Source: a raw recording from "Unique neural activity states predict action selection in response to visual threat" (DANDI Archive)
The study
The authors repeatedly show behaving adult fruit flies a looming visual object, a model of an approaching threat, while imaging calcium across the brain. They ask how a visual threat relates to activity in different brain regions, and how brain state relates to the fly's action.

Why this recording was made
It is one fly (fly-250) of a collection made to compare brain-wide activity across many presentations and behaviours; it was not chosen for what it shows. Volumetric two-photon imaging of GCaMP6f (brighter when calcium rises) covers the central brain, with the optic lobes at either side. Left: fluorescence, fixed contrast. Right: dF/F against the first 1.5 s, orange up, blue down, black zero, range ±7.6%. The clip averages 198 presentations, about 7.5 s apart, and 30 planes (150 µm of depth). It runs 0 to 7 s in 0.1 s steps, but each volume took 0.53 s and 0.2 s Gaussian weighting was applied. Loom: 2.0 to about 3.0 s, aligned to about 0.5 s. Pixels 1.31 µm, enlarged from 7.8 µm sampling. Slow drift was removed; motion was not corrected. Single cells, single trials and fly movements cannot be seen. Mottling may be noise, paired orange and blue edges brain movement, and even change outside the brain stray screen light. Orientation may be rotated or mirrored.

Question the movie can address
Does the calcium signal change around the looming stimulus and, if so, where, when and in which direction?

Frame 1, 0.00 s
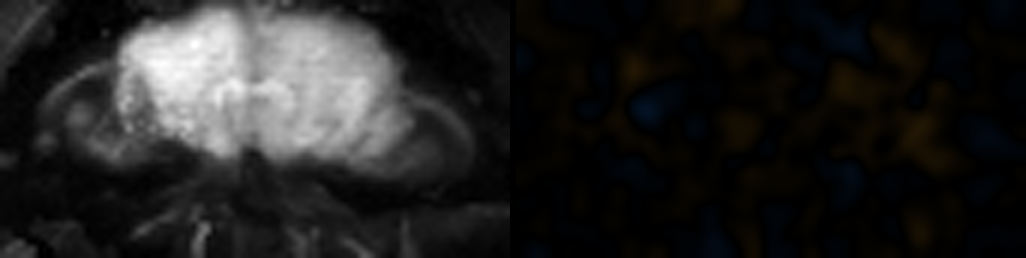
The fly's central brain holds most of the GCaMP6f signal here, as two dense lobes of synaptic neuropil meeting at the midline, with a paired arch between them that is probably part of the central complex. The dimmer, curved neuropils on either side belong to the optic lobes. One hemisphere is brighter than the other, which could reflect indicator expression, tilt or optical access as easily as calcium.

In other work on flies, optic-lobe columnar neurons such as LC4 and LPLC2 detect the speed and expansion of a looming edge. Their axons end in optic glomeruli of the lateral central brain, where they drive descending neurons, including the giant fibre, that trigger escape. Wider circuits, shaped by walking and arousal, influence whether and how the fly acts. The experiment asks how far a loom's effect spreads beyond this fast pathway.

Now, 2 s before the loom, the averaged brain is at its reference state: dF/F shows only weak, patchy rises and falls that follow no neuropil and also occur outside the brain, so they are probably noise. Near-zero change is partly built in, since this period defines the baseline. It does not mean silent neurons, and with looms about 7.5 s apart, some aftermath of the previous one may remain.

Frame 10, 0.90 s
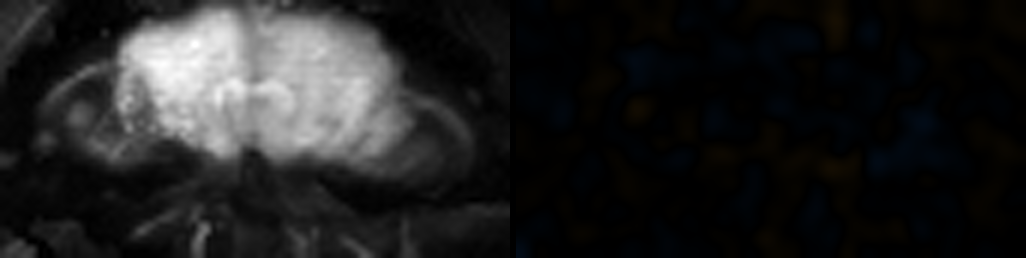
The central brain stays at its baseline, with the loom still 1.1 s away and no calcium event beyond a faint shared swing. The weak, mostly positive patches over the brain at the start give way by about 0.6 s to a broad dip of 0.3 to 0.7%, deepest near the midline and across the dimmer hemisphere. That dip has largely faded by 0.9 s, leaving a small low patch toward the optic lobe on that side. It lies almost entirely within the brain but crosses the midline and fills no single neuropil, so it is probably leftover spontaneous activity shared across regions, or slight brain movement, as much as noise.

A slight fall in shared activity left over from the previous loom is possible, but a brief dip that recovers does not look like a steady decay. Averaging nearly 200 presentations shrinks activity not locked to the loom, such as spontaneous walking bouts, without removing it, so this nearly flat average can hide a busy brain on individual trials. It sets the noise level that any loom response must exceed: the brain-wide mean wanders by about 0.2% either way.

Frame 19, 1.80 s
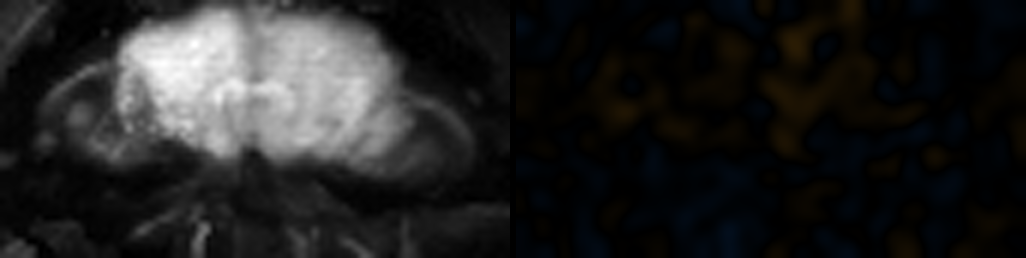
The central brain begins to drift slightly above baseline just before the loom, but this is not yet a convincing response. Weak rises around 1.0 to 1.2 s fade by 1.4 s. From 1.5 s a branching patch in the dimmer hemisphere, beside the midline, strengthens steadily to 1.8 s, and fainter patches join it across the brighter hemisphere toward its optic lobe. The rise is still a small fraction of the display range and fills no recognisable neuropil.

Its persistence and its concentration over the brain, while tissue below turns faintly negative, make it less noise-like than the earlier swings. It could be the first edge of the loom response, because alignment is good only to about 0.5 s and slow volumes plus smoothing spread signal backward in time. Expectation of a regularly repeated loom is possible but untested here. Noise also remains plausible, since after 1.5 s the signal is no longer held near zero by the baseline.

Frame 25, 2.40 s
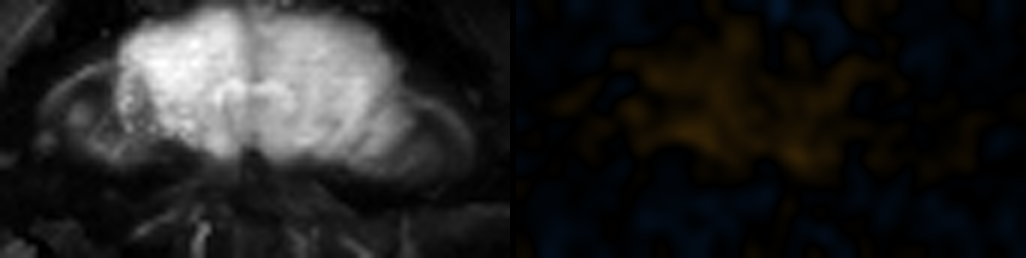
The central brain now shows a coherent calcium rise as the loom expands, the first change here that follows part of the brain's own outline. By 2.0 to 2.1 s, weak patches join along the central brain's margin facing the dim tissue below. From 2.2 to 2.4 s the rise fills most of the brighter hemisphere and crosses the midline into the inner part of the dimmer one, whose outer part stays near baseline. It is still small, about 0.5 to 1.4% dF/F and strongest along that margin, while surrounding tissue stays near or below zero. That contrast argues against stray screen light, and the lack of matching opposite edges argues against simple brain movement.

Visual drive spreading beyond the optic glomeruli could produce this, as could arousal or motor activity recruited by the loom. The optic lobes show only faint, mixed change, but averaging 30 planes could dilute a few active columnar neurons, and 0.53 s volumes cannot order the regions. The upper part of the earlier branching patch has faded, so that part was probably noise rather than the response's starting point.

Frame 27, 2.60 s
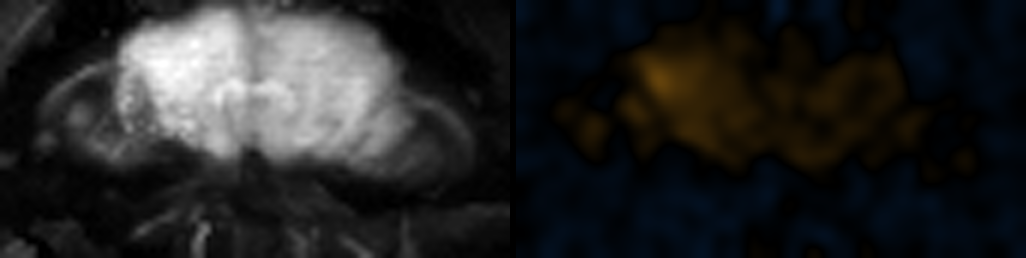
The central-brain calcium rise is strengthening as the loom continues, and it is becoming lopsided. A focus in the outer part of the brighter hemisphere, away from the dim tissue below, was barely distinct at 2.4 s. It grows through 2.5 s and is the strongest response by 2.6 s, at about 3% dF/F, overtaking the margin that led before. The other hemisphere gains more modestly, filling in toward its outer edge. Outside the brain the signal falls evenly on all sides and faster than before, probably because the growing dark object dims the stray screen light; brain and stimulus are therefore changing together within the movie's timing.

A focus this lateral could include neuropil receiving optic-lobe output, but the depth average prevents naming it. A loom seen mainly by one eye could produce the asymmetry, as could unequal optical access or local brain movement, although no clear matching negative edge appears. The broader rise alongside it suggests wider recruitment, perhaps including arousal or motor signals. The optic lobes remain patchy, so this average shows no clear optic-lobe lead.

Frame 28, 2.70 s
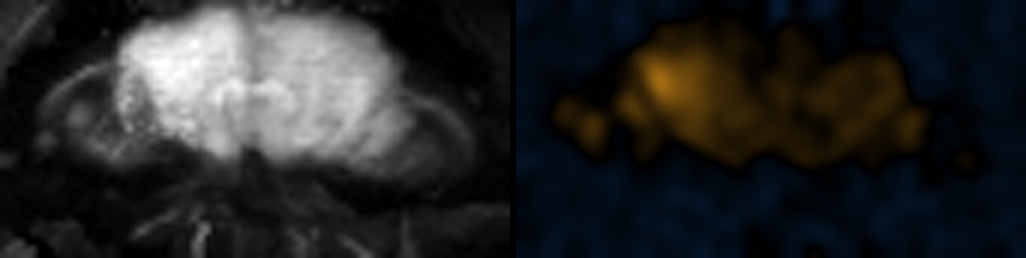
The loom-evoked calcium rise is accelerating at the focus in the outer part of the brighter hemisphere. In 0.1 s its peak goes from under half to a little over half the display range, roughly 4 to 5% dF/F, without shifting position. A weaker shoulder spreads toward the midline, while the midline itself and the other hemisphere gain much less. Growth in place with a graded shoulder fits a local population driven harder as the object expands, with weaker recruitment around it; sideways brain movement should add a strong negative edge, and none appears.

Two smaller patches, one at the border with the neighbouring optic lobe and one within it, also strengthen, as does the outer edge of the dimmer hemisphere. Their persistence makes noise less likely, and they could include visual input or its targets. They rise together with the focus, so the slow, smoothed volumes cannot show whether vision, arousal or motor activity leads.

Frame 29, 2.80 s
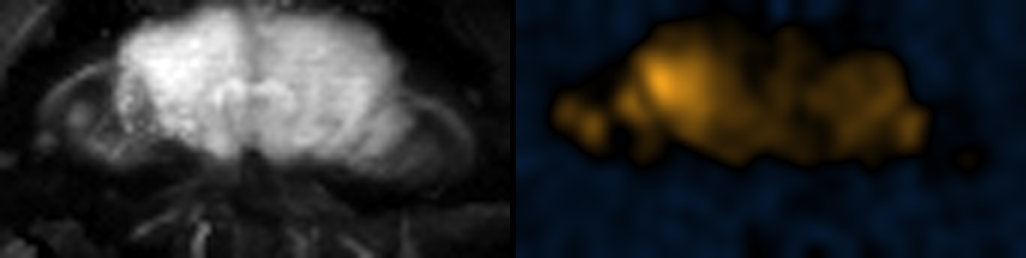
The loom-evoked calcium rise keeps climbing steeply in the outer part of the brighter hemisphere as the object nears the end of its expansion. The focus stays in place while its peak goes from a little over half the display range to most of it, roughly 6 to 7% dF/F, and its shoulder toward the midline strengthens too. The patches at the optic-lobe border and within that lobe grow by a similar proportion, remaining separate from the focus. This shared time course fits linked visual regions, or one common drive such as arousal, better than activity travelling from one to the next, although slow volumes could hide a short delay.

The other hemisphere also gains, most clearly at its outer edge, so recruitment is bilateral but unequal. dF/F already corrects for resting brightness, so brighter indicator alone should not create this asymmetry, though extra background light could dilute the dimmer side. In other work, many loom detectors fire most late in expansion, which would suit this steep climb.

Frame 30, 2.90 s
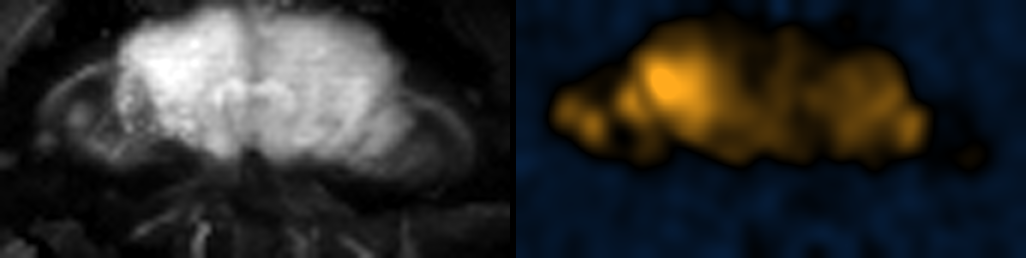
The neurons in the outer part of the brighter hemisphere are still gaining calcium as the loom reaches its final expansion, with no sign of a plateau. Their focus now exceeds the 7.6% display limit across a compact patch, but the fluorescence itself is not saturated there and puts its peak near 9%, up from about 7% at 2.8 s. The shoulder toward the midline rises clearly too, to about 4.5%, while the midline itself stays weak. GCaMP6f outlasts the spikes that load it with calcium, so a signal still climbing this fast means continuing input, probably synaptic drive accumulating in this region rather than the tail of an early burst.

The optic-lobe border patch and the one within that lobe strengthen in place, and the slightly negative gap between them returns to about zero. Losing that dip as its neighbours grow argues further against brain movement, which should deepen it. The opposite hemisphere's outer edge also gains, so both sides remain engaged, unequally. Vision, arousal and motor feedback all still fit.

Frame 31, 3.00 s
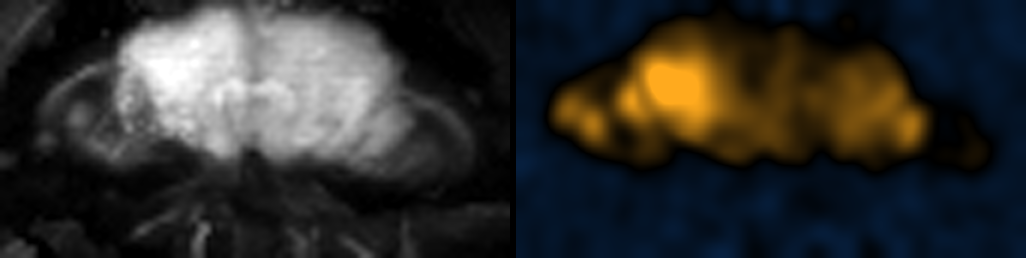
The loom-driven calcium rise continues to the nominal end of the expansion, but its outer focus is starting to level off, and the strongest response now takes in more of the brighter hemisphere. In the fluorescence the outer focus gains about 1% in this step, half its earlier pace, to reach roughly 10% dF/F, while the shoulder toward the midline still gains almost as fast as before. The region above the 7.6% limit therefore grows mostly toward the midline. That need not be activity travelling inward: neighbouring neuropil recruited slightly later or more slowly by the same drive, or sampled at another moment of the 0.53 s volume, is the simpler reading.

The optic-lobe border patch brightens in place, as do the patch within that lobe and the opposite hemisphere's outer edge; the midline stays weak. Across these regions calcium is still entering faster than it is cleared, although the indicator's lag and smoothing blur exactly when input ends. The even negative shift outside the brain probably reflects less stray light as the screen darkens. The same loss would hide only about half a per cent of the brain's rise, so it masks the response slightly rather than creating it.

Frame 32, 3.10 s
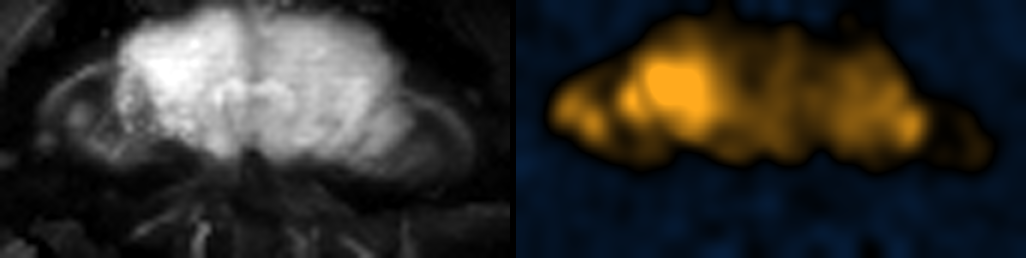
The outer focus has reached its calcium peak just after the nominal end of the loom, while nearby regions still gain. The fluorescence there holds near 10% dF/F, already a touch lower at the outer side, and rises a little more on the inner side, so the area above 7.6% extends only slightly toward the midline and the margin facing the dim tissue. Input to the outer part has probably weakened until it only balances calcium clearance; the indicator's slow decay would keep the signal high even after spiking falls.

The optic-lobe border patch climbs to about the display limit, still separate from the focus, and the opposite hemisphere's outer edge gains by a similar amount, to about 5.4%. The opposite optic lobe, mostly near zero at 3.0 s, turns weakly positive over more of its area. Most of that latest step can come from returning screen light, because the negative shift outside the brain eases at the same time. However, that lobe has stayed above its dark surroundings throughout the expansion, so the screen's dimming was probably hiding a weak visual response on that side too.

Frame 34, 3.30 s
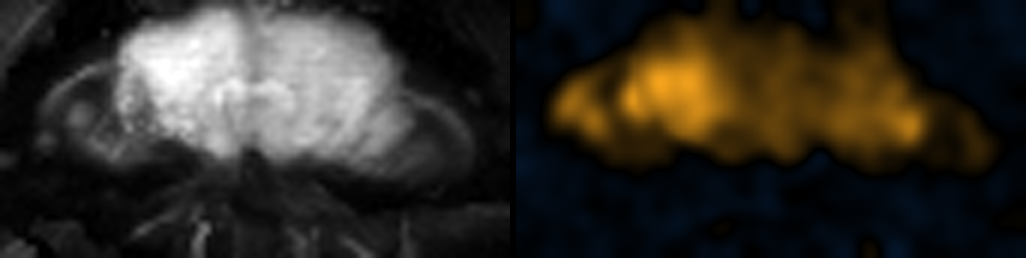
The neurons at the main focus have passed their calcium peak and are now declining, shortly after the loom's nominal end. The area above 7.6% shrinks at 3.2 s and is gone by 3.3 s, leaving two slightly stronger spots that could be adjacent neuropils or just uneven noise. Clearance now outpaces calcium entry, so input has probably dropped sharply. A fall this quick is plausible for GCaMP6f and argues against sustained strong drive here.

The optic-lobe border patch, the patch within that lobe and the opposite hemisphere's outer edge also weaken in place, more modestly. Meanwhile, the midline and less active parts of both hemispheres hold or rise slightly, evening out the response. The negative shift outside the brain is fading at the same time, and returning screen light can account for about half of the midline's gain and all of the small gain in the opposite optic lobe. The remaining midline rise is slight, but it comes as the focus is falling, which fits slower, wider recruitment, such as arousal or motor activity.

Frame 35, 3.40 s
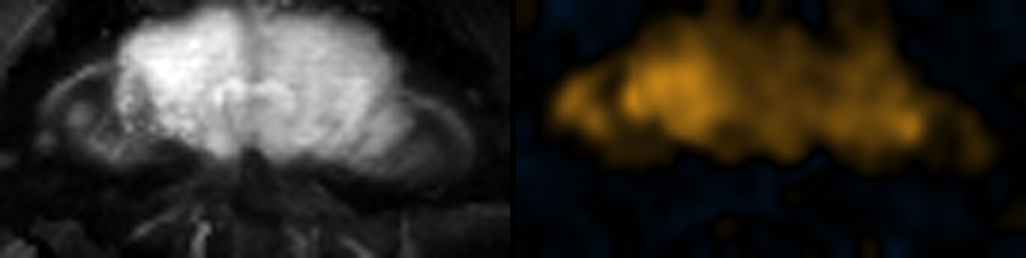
The neurons at the main focus are losing calcium quickly, with no sign of renewed drive after the loom. In 0.1 s the focus falls from close to the display limit to roughly three-quarters of it, about 5.5 to 6% dF/F, and its two stronger spots fade in place together. A loss of about a fifth in that time approaches what GCaMP6f could show if input had largely stopped and the cells were simply clearing calcium, so little new input is probably arriving here.

The optic-lobe border patch and the patch within that lobe also fall, a little more slowly, and the border patch now nearly matches the focus. The opposite hemisphere's outer edge loses less, so the response becomes less lopsided. The midline and weaker regions roughly hold, no longer clearly gaining. Their persistence could reflect slower input, such as arousal or motor activity, but tissue outside the brain keeps returning toward zero, so recovering screen light may be hiding a small decline.

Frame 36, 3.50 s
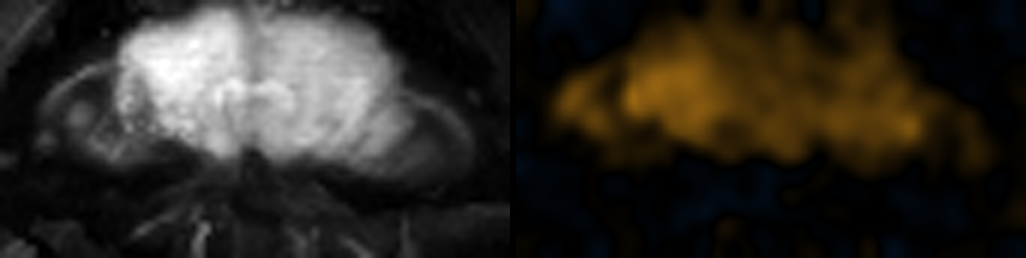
The neurons at the main focus keep clearing calcium at close to the fastest rate GCaMP6f would be expected to show, so the drive that built this response has probably largely ended. The focus drops from about three-quarters of the display range to a little over half, roughly 4 to 4.5% dF/F, fading in place. Active inhibition could help silence these cells, but passive clearance after the input stops is enough to explain the fall.

The optic-lobe border patch declines more slowly: since 3.1 s it has kept nearly three-fifths of its signal, against less than half at the focus, and the two are now about level. Slower clearance or some lingering input could explain that. The patch within that optic lobe and the opposite hemisphere's outer edge also fade. The midline and weaker inner regions change little, leaving a broader, flatter response. Tissue outside the brain shows little further recovery here, so returning screen light is a weaker explanation for this persistence, but slow signals from arousal or movement remain unproven.

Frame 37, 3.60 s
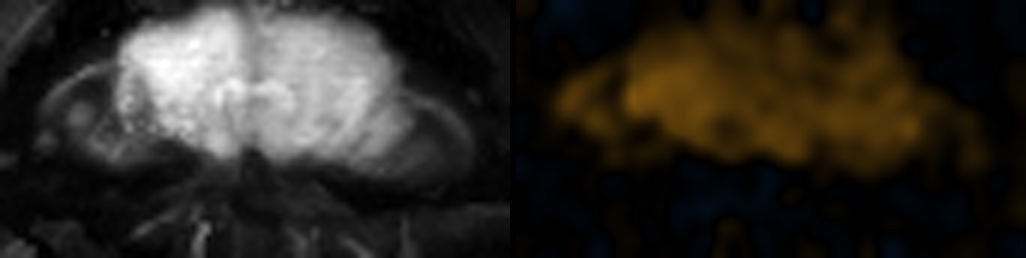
The loom-evoked calcium rise is losing its lateral peaks, while the margin facing the dim tissue has begun to rise again. The main focus falls from a little over half the display range to somewhat under half, roughly 3 to 3.5% dF/F, so little new input is probably reaching it. The optic-lobe border patch now declines by nearly the same fraction, which weakens the case for lingering input there. The focal spot at the opposite hemisphere's outer edge fades too, consistent with visually driven populations on both sides clearing calcium together.

The margin near the midline had sagged after the loom, but from about 3.4 s it turns upward, and its outer end in the dimmer hemisphere follows. A gain of a few tenths of a per cent is still small, yet slow clearance can only make a signal fall, so fresh input or slight brain movement must be involved. The midline and inner regions lose much less than the focus, and slower arousal or motor-related activity could sustain them. Tissue outside the brain stays near or slightly below zero, so stray screen light alone does not explain what remains.

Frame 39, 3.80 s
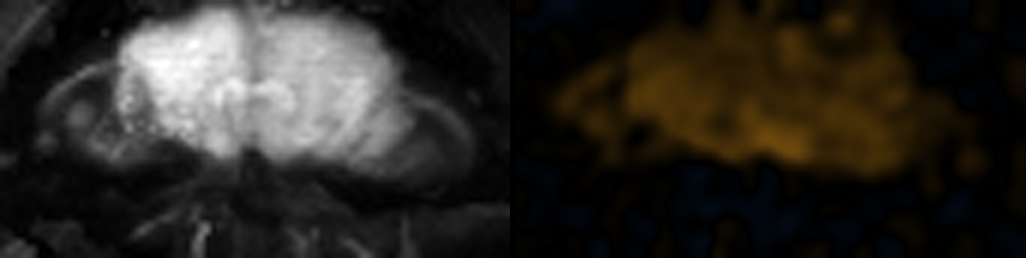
The brain's response is now led by a second, later calcium rise along the central brain's margin, while the lateral populations that peaked with the loom keep clearing. The main focus falls to roughly a third of the display range, about 2 to 2.5% dF/F, and nearly blends into its surroundings. The optic-lobe border patch and the opposite hemisphere's outer spot also fade. Beside the midline, mostly in the dimmer hemisphere, the margin facing the dim tissue climbs from a low of about 1.3 to 2.3% at 3.4 s to about 3% now, and its outer end in that hemisphere nearly doubles to about 2%.

Rising while neighbours clear implies renewed input rather than slow clearance. A walk or struggle triggered by the loom is one candidate, since in other work walking raises calcium across most of the fly brain (PMC10168698), but behaviour is not recorded here. A sideways shift of about 0.1 µm, which the rest of the tissue allows, would add only 0.3 to 0.4% at this edge; movement in depth could add more. Tissue beyond the margin remains slightly negative, so stray light is unlikely. A small spot strengthening at the dimmer hemisphere's far margin sits beside a weakening gap, so movement or noise could explain it.

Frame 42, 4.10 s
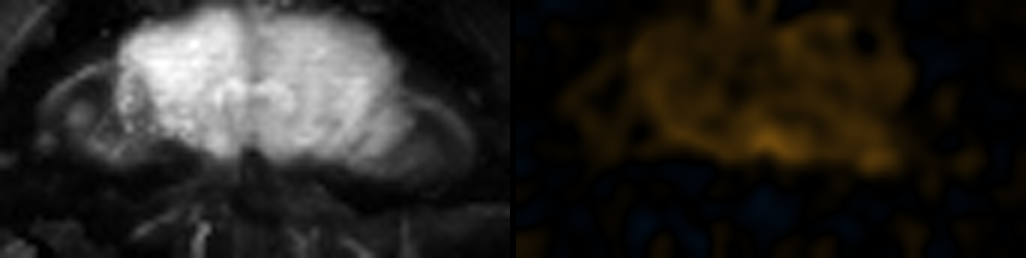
The fast, lateral part of the loom response has now nearly run its course, leaving the later elevation along the central brain's margin facing the dim tissue. The main focus falls to roughly a fifth of the display range, about 1.5% dF/F, and no longer stands out. The optic-lobe border patch and the patch within that lobe fade too, to below 1%. Their decline is slower than at 3.4 to 3.6 s, as expected once rapid clearance exposes a longer-lasting background.

The margin beside the midline reaches its second peak at about 3.3% near 4.0 s, roughly a second after the lateral focus, and has only just begun to fall. The smaller spot at its outer end in the dimmer hemisphere levels off near 2%. Renewed arousal or motor input could drive both. As the interior dims, the signal narrows to a band along the brain's edge, where movement matters most; but the opposite margin shows no broad negative edge and the tissue shifts sideways too little to account for it, so only movement in depth is a serious rival. At that far margin, the earlier small spot weakens as its neighbouring gap deepens, favouring noise or local movement there.

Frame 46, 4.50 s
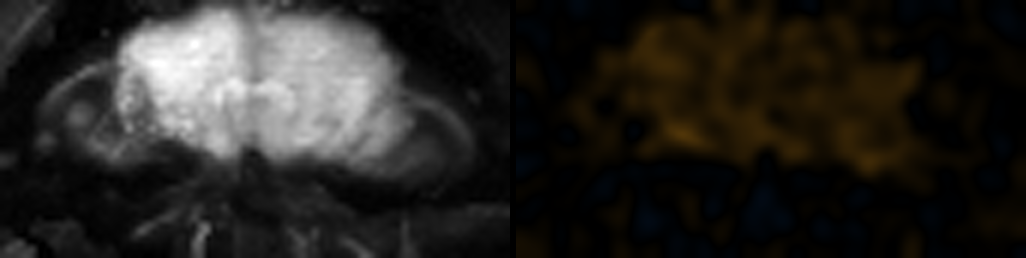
The later activity along the central brain's margin is now subsiding near the midline but not everywhere, leaving a weak calcium elevation shared across both hemispheres. The patch beside the midline, about 3% at 4.1 s, fades in place to less than half that by 4.5 s, and the spot at its outer end falls more gently. Loss at this pace fits GCaMP6f clearing after input drops. A smaller patch on the same margin in the brighter hemisphere moves the other way, edging up to about 2.2% to become the strongest spot, so the margin is not one unit sharing a single time course. The notch at the midline edge turns slightly negative as its neighbour fades, so slight brain movement could also shape this change.

The former focus in the brighter hemisphere barely declines further, at around 1 to 1.5%, as do nearby inner regions. The optic-lobe patches no longer stand out, although about 0.6 to 1% remains there. Weak lingering arousal or motor input could maintain this residue, or calcium may simply clear slowly. Tissue beyond the margin stays slightly negative, so a general gain in screen light does not explain it.

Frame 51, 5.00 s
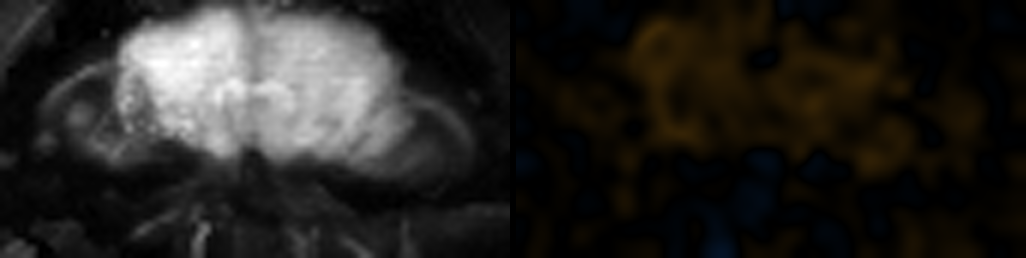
A weak, diffuse calcium elevation is now nearly all that remains of the loom response. The margin facing the dim tissue, which outlasted the lateral focus, continues to fade: its patch beside the midline drops to about 0.7%, no higher than its surroundings, the marginal patch in the brighter hemisphere dims to about 1.4%, and the spot at the far outer end weakens. Inner regions of both hemispheres change much less, staying near 1%, so the margin and this residue are probably partly separate. The optic-lobe border patch has fallen close to zero.

The main focus was losing about a fifth of its signal every 0.1 s after its peak. Clearance at that rate would have left almost nothing by now, so slow clearing alone is an unlikely cause of the residue there. Weak ongoing input, perhaps from arousal or walking, is more plausible, but a small baseline shift is also possible. The deepening negative patches at the midline notch and near the opposite midline edge are noise-sized or slight movement, and are not convincing inhibition.

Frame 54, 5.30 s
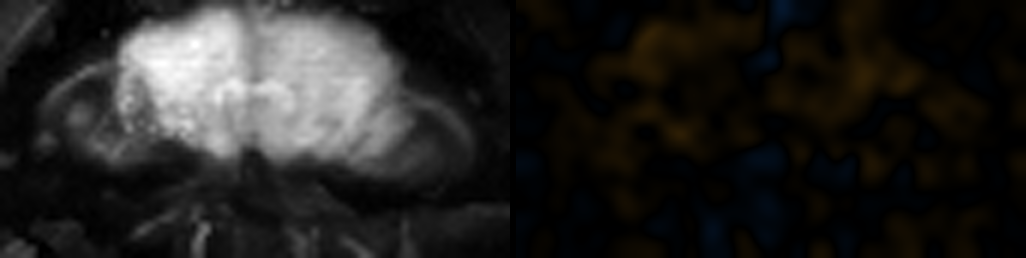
The last shared calcium elevation is breaking up, and the inner central brain is returning to baseline about 2 s after the loom. Around the midline and its arch, a residue that had held near 0.8 to 1% falls within 0.3 s to about 0.1%, and the former focus drops almost as far. Weak patches remain around it and farther out in both hemispheres. Any input sustaining the inner residue is therefore probably ending, and a fixed baseline shift is a poorer explanation there. The fall is quicker than GCaMP6f clearance alone would allow, however, so a small shared fluctuation like those seen before the loom, or slight movement, is probably superimposed. The outer patches could reflect lingering arousal or walking-related input, but are now close to the noise level.

The negative patch near the opposite midline edge deepens and joins another at that edge. Its position along the groove between hemispheres makes slight movement more likely than inhibition, though a small undershoot is possible. The baseline was measured later after the preceding loom than this moment is after the current one, so recovery this early suggests little carryover in the inner brain.

